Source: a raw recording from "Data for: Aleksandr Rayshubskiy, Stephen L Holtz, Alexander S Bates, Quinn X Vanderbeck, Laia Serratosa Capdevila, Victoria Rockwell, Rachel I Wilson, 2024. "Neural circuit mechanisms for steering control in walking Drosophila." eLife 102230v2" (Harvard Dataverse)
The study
The paper concerns neural circuits for steering in walking Drosophila. This part of the deposit is volumetric two-photon imaging of the central complex: 177 trials of 60.5 s from four experimental and four control flies. File labels suggest GCaMP6f in E-PG compass neurons, with pump puffs (presumably ATP) meant to activate P-EN1 neurons through the P2X2 channel; controls lack the P-EN1 driver. All of this is inferred.

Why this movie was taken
It is one trial of that collection, experimental fly 19, trial 11, not chosen for what it shows. The unlabelled channel thought to log puffs has no pulse here. The fly is inferred to be tethered on a ball; walking is not shown. Top: green is channel 1 (inferred GCaMP6f), magenta the red detector (source unknown). Bottom: green dF/F of the same field, black-red-yellow-white for 0 to 1.3, where F is each pixel's 20th percentile. 250 frames, 0.2420 s each, 0 to 60.5 s. Each frame averages 3 volumes of 16 planes, so depths overlap. Smoothed, with no motion correction: brain movement can also change dF/F. Neuropil, orientation and scale are unknown.

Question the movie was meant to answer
Without a logged puff, does the green signal change over the minute, and if so where and when?

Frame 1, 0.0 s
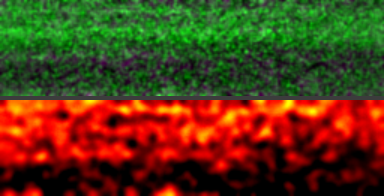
The system is inferred to be the fly's compass. E-PG neurons take input in wedges of the ellipsoid body and send axons to the protocerebral bridge. In other work their activity forms a single bump, about 100 degrees wide, that moves around the ellipsoid body as the fly turns, while P-EN neurons, driven by turning, feed back onto E-PGs at an angular offset and shift it (PMC5440168). ATP puffed onto P-EN1 cells carrying P2X2 channels should push that bump artificially. With no puff logged, this trial instead asks what the circuit does spontaneously, with GCaMP6f reporting calcium as a slow proxy for E-PG firing.

This frame probably does not show the ellipsoid body as a picture. Another trial of this fly shows the ring clearly, whereas here the tissue is the same from side to side, and its profile from top to bottom resembles a cut through the middle of that ring. The fast scan axis was therefore probably hardly sweeping, so each row samples nearly one place. On this reading the bright band is the ring's upper limb, the dark zone below is its central gap and the bottom margin is the start of its lower limb.

E-PG calcium is moderately raised in the upper limb (dF/F about 0.4) and low in the lower one. The band's width says nothing about how many wedges are active, and patches along it are noise. A bump should appear as one limb brightening at a time, with both dim when it sits in wedges off the line.

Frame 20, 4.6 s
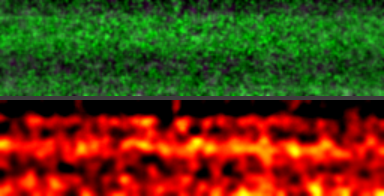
The inferred E-PG cells of the upper limb fire in strong bouts without a logged puff, and by the end calcium passes to the lower limb. Corrected for displacement, the upper limb's dF/F reaches about 1.0 at 0.7 s, falls to 0.3 by 1.5 s and is high again, around 0.8 to 1.1, for most of 2.2 to 3.9 s. It is down to 0.2 by 4.6 s. The bottom margin meanwhile climbs from about 0.1 to 0.5, beginning at 4.1 s. A heading bump leaving one set of wedges for another would give this exchange, although the wedges off the line are not seen.

Displacement is superimposed. At 2.9 and again at 4.6 s the profile shifts downward by about 4 to 6% of the field's height in the red detector as well as in GCaMP6f, which empties the band's upper edge. The limb stays bright through the first shift, so displacement does not set its brightness. A downward shift would not brighten the bottom margin before it begins, so the lower limb's rise is better explained by calcium. Recurrence makes a simple start-of-scan effect unlikely. P-EN1 drive cannot be inferred.

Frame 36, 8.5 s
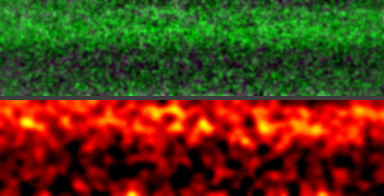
E-PG calcium in the lower limb peaks and then declines as the upper limb partly recovers, while the profile is displaced twice. The bottom margin reaches dF/F of about 0.6 at 5.1 s with the upper limb near 0.1, is still about 0.4 at 7.8 s, and falls to about 0.1 by 8.5 s, when the upper limb has risen to 0.4. This loose exchange is what a bump moving between wedges would give. Both limbs are low between about 6.0 and 7.3 s, when such a bump could sit in wedges off the line, or firing could simply be weak.

At 6.3 to 6.6 s the upper edge drops to or below baseline while a strip along the band's lower edge rises, then the pattern reverses by 7.3 s, with a smaller repeat at 7.5 s. The red detector shows the same shift, about 6% of the field's height, so calcium passing between cells is not the cause. Muscle contraction moves the head in fly preparations, which is why some workers immobilise the proboscis (PMC8846588), but no such behaviour is visible here and an unsteady scan position would look the same. Patches within the band are noise.

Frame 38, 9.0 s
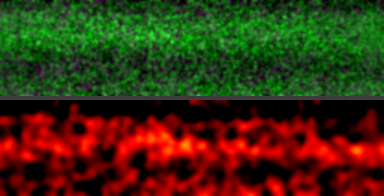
The upper limb's inferred E-PG calcium eases, and then the profile shifts downward again. dF/F in the band falls by about a third at 8.7 s with its edges still in place. By 9.0 s the upper edge is at or below baseline and the remaining signal lies lower, displaced by about 5 to 6% of the field's height in the red detector too. Shifts of this kind also occurred at 2.9, 4.6 and 6.3 s, with a smaller one at 7.5 s, so the movement recurs roughly every one to two seconds. A repeated muscle action would do this, although the fly's behaviour is not shown and an unsteady scan would too.

The first step is modest enough for GCaMP6f decay as firing slackens. It precedes the shift, so in-plane displacement does not explain it, but a small change of depth could. The lower limb stays near 0.2, so no transfer between limbs accompanies this dimming.

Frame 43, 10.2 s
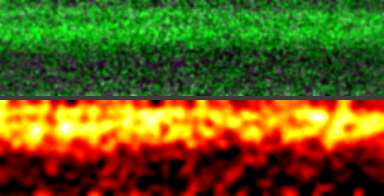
The displacement ends first, and then the E-PG cells of the upper limb switch on within one frame. The shift has almost gone by 9.5 s and is absent by 10.0 s. The upper limb stays quiet meanwhile, at a dF/F of about 0 to 0.2, while the lower limb rises to about 0.4 at 9.7 s and falls back to 0.1 by 10.0 s. At 10.2 s the upper limb jumps to about 0.7. Lower-limb calcium thus fades just before the upper limb brightens, as when a bump reaches the upper wedges, although the step is too fast and the view too narrow to show a path.

Because position recovers before brightness, displacement does not explain the rise. Uniform stray light or laser power should also have raised the central gap, which stays low. GCaMP6f can rise this fast, so E-PG calcium entry is now the likelier cause, with a change of depth as the alternative. P-EN1 drive remains untested.

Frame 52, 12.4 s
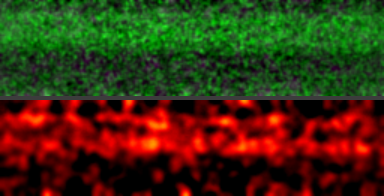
The upper limb's E-PG cells fire in two bouts, and a displacement during the second shows that brightness and position are separate. Corrected for displacement, dF/F is 0.7 at 10.2 to 10.4 s, 0.3 at 10.7 to 10.9 s, 0.5 at 11.2 s and 0.8 at 11.7 s, then 0.3 by 12.1 s. The peaks are about 1.3 s apart, with no logged puff. The lower limb stays near 0 to 0.1, so the activity seen is confined to one side of the ring, as a heading bump should be.

At 11.9 s the whole band lies lower by about 8 to 10% of the field's height, the largest shift so far, yet the limb remains bright at about 0.6. The dim frames at 10.7 to 10.9 and 12.1 to 12.4 s are also shifted down, which accounts for their emptied upper edge. Because the larger shift left the limb bright, the dimming itself is better explained by falling calcium, which GCaMP6f could show within half a second, although a depth change accompanying only some shifts remains possible.

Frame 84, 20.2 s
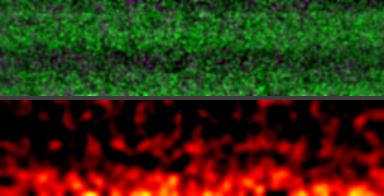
The inferred E-PG signal moves from the upper limb to the lower one during this interval. The upper limb dims by 13.6 s, brightens once more to dF/F of about 0.6 at 15.6 s, and is then near baseline from 16.0 s on. The lower limb takes over with separate bursts, about 0.8 at 18.2 s and 1.1 at 19.4 s, and is at 0.5 and rising at 20.2 s, beyond a gap that stays much dimmer. In these bursts the profile is nearly in place and the red detector hardly brightens, so tissue entering the field or a change of focus is less likely than E-PG calcium in the lower wedges. A bump that has moved there would also leave the upper limb dim, but two independent groups of active cells would look the same on this line.

Downward displacements continue in between, at 13.8, 14.6, 15.8 to 16.3, about 17 and 18.7 s, each lowering the upper edge and raising a strip along the band's lower edge. The one at 15.8 s, about 8% of the field's height, begins just as the upper limb dims, so part of that fall could come with the movement.

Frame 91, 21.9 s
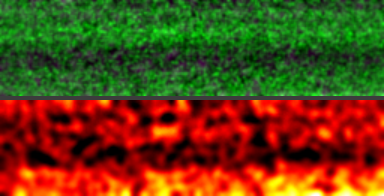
The E-PG cells of the lower limb stay active while those of the upper limb begin to recover. The lower limb climbs from dF/F of about 0.5 at 20.2 s to 1.0 at 20.9 s and eases to 0.7 at 21.9 s. The upper limb is near baseline at 20.4 s and reaches only about 0.2, or 0.3 to 0.4 before correction for displacement, by 21.9 s. The gap between them stays much lower, arguing against uniform stray light.

The two limbs follow different schedules, so they report different cells rather than one shared calcium change. Displacement is small apart from a brief downward shift near 21.4 s, and the red detector does not brighten with the lower limb, so a sustained change in position or depth is a weaker explanation than firing that persists for more than a second. The overlap at 21.9 s fits a bump between the two sets of wedges only if it is broad; slow decay in one while the other starts would also produce it.

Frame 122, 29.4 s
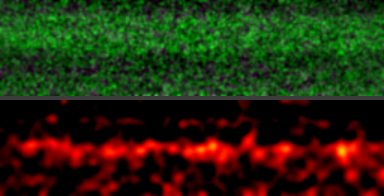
E-PG calcium passes from the lower limb to the upper one and then fades. Between 21.9 and 22.8 s the lower limb falls from dF/F of about 0.7 to 0.2 while the upper rises from 0.2 to 0.6. This is the clearest exchange so far, and a heading bump moving between the two sets of wedges would give it. The lower limb rebounds to about 0.5 at 23.3 s with the upper still near 0.5, so the exchange is not clean. Both are low by 24.3 to 25.5 s, as if activity had weakened or moved to wedges off the line.

The upper limb then fires two shorter bouts, peaking at about 0.45 at 26.2 s and 0.5 at 27.5 s, while the lower limb stays at baseline. It is dim by 28.2 s, when what remains lies along the upper edge, consistent with a slight upward displacement. By 29.4 s the profile has shifted down by about 8% of the field's height, leaving the upper tissue at or below baseline and a narrow strip at the band's lower edge. The red detector shifts too, so that strip is displaced tissue, not newly active cells.

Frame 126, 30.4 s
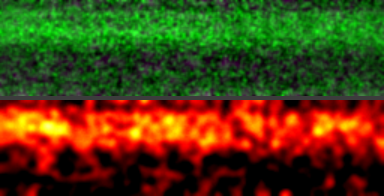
The tissue largely returns from its displacement, and then the upper limb's E-PG cells become active. The shift shrinks from about 8 to 2% of the field's height between 29.4 and 29.9 s, while the upper limb stays near baseline. Corrected for what displacement remains, its dF/F is then about 0.2 at 30.1 s and 0.5 at 30.4 s. The lower limb stays at baseline and the gap low, so the change is confined to one side of the ring.

The order repeats that between 9.2 and 10.2 s. An animal that moves and then turns could link the two, or a tissue settling in depth could refocus the limb, but two frames is ample time for GCaMP6f to rise and the low gap argues against uniform stray light. Whether the order is more than chance cannot be judged from two cases. The brighter patches along the band are noise and do not bear on heading.

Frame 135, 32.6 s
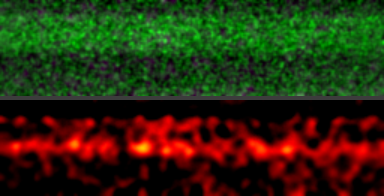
The upper limb's E-PG activity subsides before the profile shifts. Its dF/F is about 0.5 at 30.6 s and 0.2 by 30.8 to 31.1 s, recovers briefly to 0.35 at 31.3 s, and declines through 0.2 at 32.1 s. The edges stay in place or slightly high until then. By 32.6 s the upper edge is at or below baseline and a strip along the lower edge is raised, a downward displacement of about 6% of the field's height. The lower limb remains at baseline throughout.

Dimming without loss of the upper edge separates brightness from in-plane position. Falling E-PG calcium fits, since GCaMP6f can decay this much in about half a second; defocus would look the same in one limb. With neither limb bright by 32.6 s, E-PG firing on the line is weak, and a bump elsewhere on the ring would not be seen. The bright patch that recurs along the band is no evidence of local activity, because position along the band carries almost no information here.

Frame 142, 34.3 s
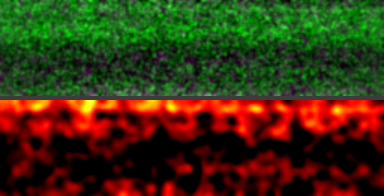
The inferred E-PG cells of both limbs stay weakly active while the tissue returns from its downward shift and then moves the opposite way. By 32.8 s the band is back in place and the upper limb's dF/F stays at about 0.1 to 0.2, with the lower limb at baseline. No bright state follows this return, so activity does not simply follow each movement.

At 34.3 s the upper edge jumps to roughly 0.5 to 0.9, the band's lower part goes dark and the raw band ends higher. Upward displacement predicts all three and appears in the red detector too, at about 3% of the field's height; once it is allowed for, the limb is hardly brighter, near 0.2. The upper-edge gain is therefore mainly displaced tissue rather than a burst of firing. The bottom margin changes little, so the lower limb does not join in.

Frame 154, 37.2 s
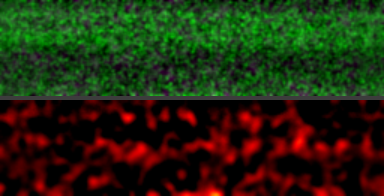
The upper limb's E-PG cells fire a series of bouts while the tissue sits slightly high. Corrected for displacement, dF/F peaks at about 0.7 at 35.0 s, 0.6 at 36.0 s and 0.5 at 36.7 s, falling to about 0.3 in between. The bright state that looks sustained is thus a train of pulses about 0.7 to 1 s apart, spaced widely enough for GCaMP6f to decay partly between them. The lower limb stays at baseline, so activity is confined to one side of the ring.

The upward displacement, about 2 to 4% of the field's height, exaggerates the upper edge but does not produce the rises deeper in the band. By 36.9 s the limb has dropped to about 0.1 with its position unchanged, and only at 37.2 s does the profile shift down and leave a faint broken strip along the lower edge. The collapse therefore precedes the downward shift. Rapidly falling calcium fits, and a loss of this size within one frame is near the fast limit for GCaMP6f, so some defocus may contribute.

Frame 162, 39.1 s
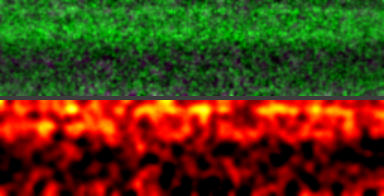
E-PG activity stays weak in both limbs while the tissue returns, shifts down and returns again, and only at the end does the upper limb rise. At 37.4 s the downward shift has gone and the upper edge recovers to about 0.4, but the limb as a whole is near 0.1. By 38.1 s the edge is below baseline and a strip along the lower edge is raised, a downward shift of about 4 to 5% of the field's height that the red detector also shows.

The shift is nearly gone by 38.9 s. At 39.1 s the limb rises modestly, to dF/F of about 0.35 once a small upward displacement is allowed for, with the lower limb near 0.1. This is weaker than the bouts around 35 s. Renewed E-PG calcium or slight refocusing could produce it, and it again comes after a movement, although the quiet return at 32.8 s shows that this does not always follow. The patches along the band are noise.

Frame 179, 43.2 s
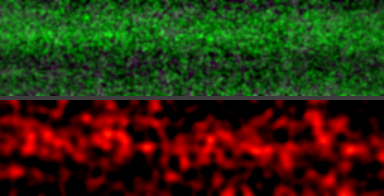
The upper limb's E-PG cells enter a bout lasting about two seconds without a logged puff, with the tissue held high for most of it. The profile first dips at 39.8 s. By 40.6 s it has moved up by about 4% of the field's height and the limb brightens to a displacement-corrected dF/F of about 0.7. It fluctuates between about 0.3 and 0.6 through 42.6 s, declines, and is near 0.1 at 43.0 to 43.2 s, when the profile shifts down by about 3%. The upper edge reads about 1 throughout because the upward shift adds to it, so the bout is weaker than those at 0.7 and 3.4 s.

The lower limb remains near 0.1, so activity is again on one side of the ring. Holding calcium up for two seconds would require continued firing, since GCaMP6f decays faster, and a bump resting in the upper wedges would supply it. The tissue is already high at 40.1 to 40.3 s while the limb is only near 0.3, so position does not set brightness, but movement and activity start and end close together. A change of behaviour driving both, or depth moving with position, could explain that.

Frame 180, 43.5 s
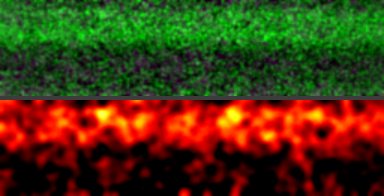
The upper limb's E-PG cells switch on again within one frame as the tissue moves back toward its usual place, so the dimming at 43.2 s was brief. Displacement-corrected dF/F rises from about 0.1 to 0.4. The gain is largest in the interior of the band, with less at its upper edge, and its lower border sharpens and sits higher as a downward shift of about 3% of the field's height shrinks to 1%.

The return accounts for the border and for part of the upper-edge gain, but not for the interior, which needs calcium entry or refocusing; GCaMP6f could report such a rise this quickly. Position and brightness recover together here, rather than in sequence as at 10.0 and 30.1 s, so no fixed delay links them. The lower limb falls slightly to baseline, so the rise is limited to one side of the ring and uniform stray light is unlikely.

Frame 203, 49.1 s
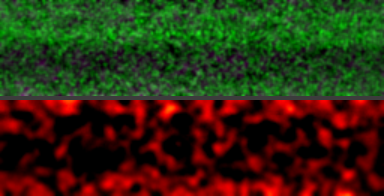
The upper limb's E-PG activity ends early in this interval, and repeated upward displacement then keeps its edge bright. Corrected for displacement, dF/F peaks at about 0.55 at 43.7 s, is 0.2 by 44.5 s and stays around 0.1 to 0.3 through 48.6 s. The fall takes less than a second, which GCaMP6f can follow as firing stops.

The upper edge still reads about 0.5 to 0.7 at 44.7, 45.7, 46.4 to 46.7 and 47.3 to 48.1 s. Each time the profile lies higher, by about 3 to 5% of the field's height, and the deeper part of the band is near baseline, so displaced tissue explains most of that signal and prolonged firing is not needed. With the lower limb also low apart from a faint rise to about 0.3 at 48.8 s, E-PG activity on the line is weak. A bump in wedges off the line would not be visible. At 49.1 s the upper limb is at baseline and the bottom margin remains slightly raised.

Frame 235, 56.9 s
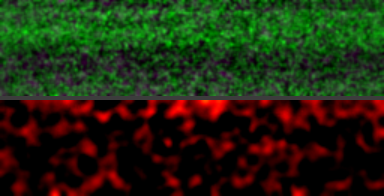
The lower limb's E-PG cells now dominate, firing in bursts while the upper limb stays at baseline. The lower limb reaches dF/F of about 0.9 at 50.3 s, falls to 0.2 at 51.3 to 51.5 s, peaks at about 1.25 at 52.0 s, stays around 0.6 to 0.9 until 53.7 s, drops to 0.2 at 54.2 s, and bursts again to 1.15 at 54.9 s before fading by 56 s. The upper limb stays within about 0.1 of baseline. A heading bump that has come to rest in the lower wedges would give this one-sided activity, although the flanking wedges are not seen.

Downward displacements recur at 49.3, 51.3, 53.9 to 54.2 and 55.6 to 56.4 s, each about 5 to 7% of the field's height, and produce the emptied upper edge and raised strip at the band's lower border. Those at 51.3 and 53.9 s coincide with falls of the lower limb and could push some of it out of the field. At 51.5 s, however, the tissue is almost back and the limb is still dim, so firing also pauses. The red detector does not brighten with the bursts, which argues against focus or new tissue. At 56.9 s both limbs are weak.

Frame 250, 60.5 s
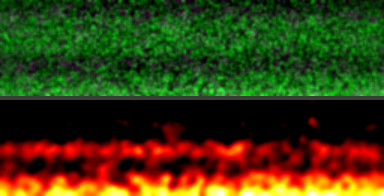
The lower limb's E-PG cells fire two more bouts while the upper limb stays quiet. The lower limb rises to dF/F of about 0.7 at 57.3 s with the tissue in place, and is gone by 58.1 s. The upper limb manages only about 0.2 at 58.8 to 59.3 s. The lower limb then climbs again to about 1.1 at 60.3 s and remains near 0.9 at 60.5 s.

Downward displacements at 57.6 to 58.3, 59.8 and 60.5 s account for the emptied upper side and the raised strip at the band's lower edge. They do not explain the lower limb, which is bright at 60.3 s with the tissue slightly high and still bright at 60.5 s with it well down. A downward shift should push the lower limb out of the field, so calcium in those cells is the likelier cause, with depth change less likely because the red detector does not rise too.

Activity here is one-sided, as a bump in the lower wedges would be, but the rest of the ring is not sampled and P-EN1 drive is untested.

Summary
The inferred system is the fly's compass. In other work E-PG neurons hold one bump of activity, about 100 degrees wide, that moves around the ellipsoid body as the fly turns, and P-EN neurons shift it (PMC5440168). Here the image is probably a line, not a picture. It has almost no side-to-side structure, and its top-to-bottom profile matches a cut through the middle of the ring seen in another trial of this fly (r about 0.93 and 0.95 in the two detectors). The fast scan axis was probably hardly sweeping. The band is then the ring's upper limb, the dark zone its central gap, and the bottom strip part of its lower limb.

The upper limb was active at 0.7, 2.2-3.9, 10.2-10.4, 11.2-11.9, 15.6, 22.6-23.3, 26.2, 27.5, 30.4, 34.9-36.7, 40.6-42.6 and 43.7 s. The lower limb was active near 5, 18.2, 19.4, 20.4-22.1, 50.1-53.7, 54.9, 57.3 and 60.3 s. They tended to alternate (r about -0.3), with clear exchanges at 4.1-4.6 s and, in reverse, at 21.9-22.8 s. For long periods both were dim.

Separately, the profile shifted down more than 20 times, by up to about 10% of the field's height, and sat high around 34-36, 40-42.6 and 44-48 s. Both detectors showed these shifts, so they are displacement of the brain or of the scan, not calcium.

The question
Largely yes. The green signal changes throughout the minute without a logged puff: in the upper limb mainly before 44 s, and in the lower limb mainly near 5, 18-23 and 50-60 s. These changes are probably calcium in part. They persist after correction for displacement, position explains only about a tenth of the upper limb's variation and less of the lower's, and in abrupt rises of about 0.35 the red detector changes by only about 0.05 or less. A depth change is not excluded, because the source of the red signal is unknown.

Where on the ring is only partly answered. One limb active at a time fits a heading bump moving on and off the line, but most of the ring is not sampled. A bump can be neither shown nor ruled out, and patches along a row are noise. P-EN1 drive is untested, because there is no puff here, and neither turning nor walking is shown.

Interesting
First, activity exchanges between the two limbs. This could be the compass bump turning with the fly between opposite wedges. I am fairly confident of the alternation and moderately confident of the bump. A full two-dimensional scan with ball tracking would test it.

Second, the active limb fires in bouts, with pulses about 0.7 to 1.5 s apart (34.9-36.7 and 50-55 s) on one side of the ring. This could reflect a bump whose strength varies with walking or turning speed, or one that leaves the line and returns. Confidence is low without behaviour.

Third, the profile jumps downward repeatedly, about every one to two seconds in the first 19 s. Muscle contraction, such as proboscis movement, could move the brain; an unsteady scan could too, since scanning was already abnormal. Confidence in the displacement is high and in its cause low. Video of the fly and the mirror position signals would separate them.

